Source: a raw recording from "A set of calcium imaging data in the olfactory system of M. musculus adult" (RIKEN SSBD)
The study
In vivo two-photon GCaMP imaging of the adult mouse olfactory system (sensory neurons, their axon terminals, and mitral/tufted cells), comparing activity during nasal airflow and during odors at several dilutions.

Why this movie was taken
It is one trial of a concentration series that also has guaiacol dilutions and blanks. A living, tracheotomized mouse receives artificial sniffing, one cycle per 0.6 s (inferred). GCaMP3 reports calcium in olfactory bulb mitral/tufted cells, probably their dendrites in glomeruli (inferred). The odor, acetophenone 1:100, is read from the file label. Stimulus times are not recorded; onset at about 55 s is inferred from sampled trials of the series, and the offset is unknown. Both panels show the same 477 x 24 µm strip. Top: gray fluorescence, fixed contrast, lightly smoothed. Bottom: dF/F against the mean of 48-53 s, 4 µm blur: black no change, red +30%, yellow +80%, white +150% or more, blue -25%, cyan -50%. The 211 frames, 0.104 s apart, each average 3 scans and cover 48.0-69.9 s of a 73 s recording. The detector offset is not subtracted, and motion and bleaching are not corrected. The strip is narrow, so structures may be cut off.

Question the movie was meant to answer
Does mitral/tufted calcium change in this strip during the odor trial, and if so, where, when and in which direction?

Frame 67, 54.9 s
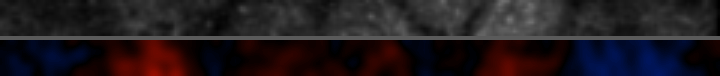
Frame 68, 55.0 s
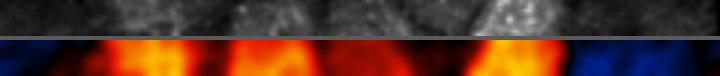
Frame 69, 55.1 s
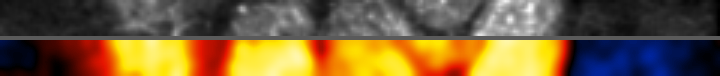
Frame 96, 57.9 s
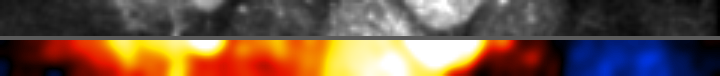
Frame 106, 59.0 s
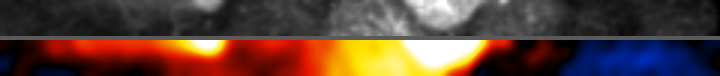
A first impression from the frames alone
Glomeruli recruited first tend to fade first, and the later ones last longest. Frames: the brightest and dimmer glomeruli rise first (54.9 s), then the late-starting one and more weakly the mid-strip one (55.0 s), then the small one (55.1 s), with the edge one reaching ceiling only near 55.9 s. Decline begins in the brightest at about 56 s, the late-starting one at 56.8 s, the dimmer one by 57-59 s and the mid-strip one at about 59 s; the small and edge ones last beyond 61 s. Known: high-affinity or strongly driven sensory neurons tend to respond early, and can adapt or enter depolarization block at high odor concentration. Inference: one variable, effective drive, may set both latency and persistence, so the set of active glomeruli changes over the odor period at constant supply. The dimmer glomerulus is a partial exception, and the onset differences are only one or two frames.

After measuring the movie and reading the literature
Glomeruli that respond first fade first
In one trial in one mouse given strong acetophenone, four smell-processing spots that lit up first went dark while the odor was apparently still on, and the two slowest stayed lit until it ended, possibly because strongly driven sensory input wears out fastest.

The claims that matter most could not be tested: no second acetophenone trial, no acetophenone dilution and no sensory-terminal recording of this strip were available.

What is seen is clear in the one trial. Six of six responding glomeruli rise within about half a second. The first four to reach half-peak lose at least 83% of their peak while odor is apparently still on; the last two keep 83-93% until about 61 s. Half-rise and half-decay are ranked alike (rho 0.94, exact p=0.017). The fine ranking is weaker than that number suggests: with onset thresholds not scaled to peak it is 0.71-0.77 and not significant, and among the four true faders it is 0.80, p=0.33. Decay of the two persisters is probably set by odor offset.

Could processing make it? Each frame averages three scans (0.104 s) and five half-rises lie within 0.15 s, so averaging could swap neighbors in the onset order. It cannot create decays seconds apart. Ripple from sniffs, display clipping and drift do not explain the split; the strip cuts off two of the glomeruli, and one may contain neighbor light.

The reader's idea is that one variable, drive, sets both times. The best test I could run is on guaiacol. Its strongest, earliest site fades to 0.54 of peak at 1:300 and keeps 0.92-0.95 at weaker dilutions: one of one site. Two acetophenone faders keep 0.74 and 0.96 of their weak guaiacol response. So fading depends on stimulus, not only on site. Against it, peak calcium does not predict persistence, pooled onset does not either (rho 0.33, p=0.11, 25 site-trials), and a strong response at 1:2700 persists. The guaiacol 1:300 ranking is only a trend (0.71, p=0.14).

I also looked for lasting silence after fading. Airflow ripple drops to about a tenth in two of four acetophenone faders, but the guaiacol fader gains ripple and the same site loses it at 1:8100 without fading. I do not use it as support.

Much of this is known. Moran et al. showed the most sensitive glomerulus adapting at high concentration while weaker ones build up, at the input to these cells. Early onset with high affinity is established; bulb-level adaptation is a live rival. The within-trial latency-decay rank is what I did not find in the passages read. The likely source paper (Iwata et al. 2017) was not readable. Verdict: observation confirmed, cause partly supported at about 50%, a new case of a known kind.

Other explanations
1. Bulb-level adaptation or inhibition of the output (25%). Storace & Cohen 2021 found output declining with steady input on repeated odor. The one suppressed region recovers at 61.0 s while 2 of 4 faders stay without airflow ripple to 69.9 s, which argues against a shared lateral inhibition but not against inhibition inside each glomerulus.
2. Chance or independent latency and adaptation (20%). One trial, six sites, five half-rises within 0.15 s, two decays censored by offset, uncorrected p chosen after viewing, weaker with fixed-threshold onset.
3. Peak normalization (part of the fine ranking): a late peak makes both half-rise and half-decay late. The fixed-threshold rho falls to 0.77, so this inflates the correlation but does not make the four-versus-two split.
4. Resting brightness or indicator nonlinearity (3%): baseline vs onset rho -0.43, vs decay -0.49; cannot explain dependence on dilution at one site.
5. Drift, bleaching, display clipping (2%): checks. Out-of-focus neighbor light may contaminate the small edge glomerulus.

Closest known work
Nearest opened: PMC8059884 (Moran et al. 2021). Glutamate input to mouse mitral/tufted dendrites: steady at low concentration, highly adapting at high; in awake mice the most sensitive glomerulus adapts more at high concentration while others build up (Fig. 5E); sniff coherence falls with concentration; input matches mitral/tufted calcium. Same kind of event. Left as new: ranking onset against decay within one trial, for this odor, which I did not see in the passages read.
PMC11908152 (opened): more sensitive mitral/tufted glomeruli are more non-monotonic with concentration; explained by inhibition, stated not to be rapid adaptation.
PMC12236928 (opened): earliest glomeruli presumed highest affinity and preserved across concentration.
PMC5890244 (opened): stronger ligand gives earlier mitral/tufted responses.
PMC8474650 (opened): output adapts while input is stable; rival locus.
PMC6666444 (Lecoq 2009) and PMC6674558 (Spors 2006): tried, not open; title or citation only.
PMC4585128: not opened; abstract opening only, habituation reflects reduced peripheral input.

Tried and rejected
My first draft used lasting loss of airflow ripple as support for exhausted input; the all-site test dissociates it from fading, so I withdrew that. It also said the fraction left at 60-61 s follows the onset order exactly; it has two adjacent swaps (rho 0.89). Peak dF/F as predictor fails. Resting brightness is weak. The weakly responding left region was excluded from the acetophenone six; including it gives rho 0.61-0.94 by onset measure. dF/F sizes are not compared between panels because offsets differ (slopes 1.6-3.0). A last search on depolarization block was refused.

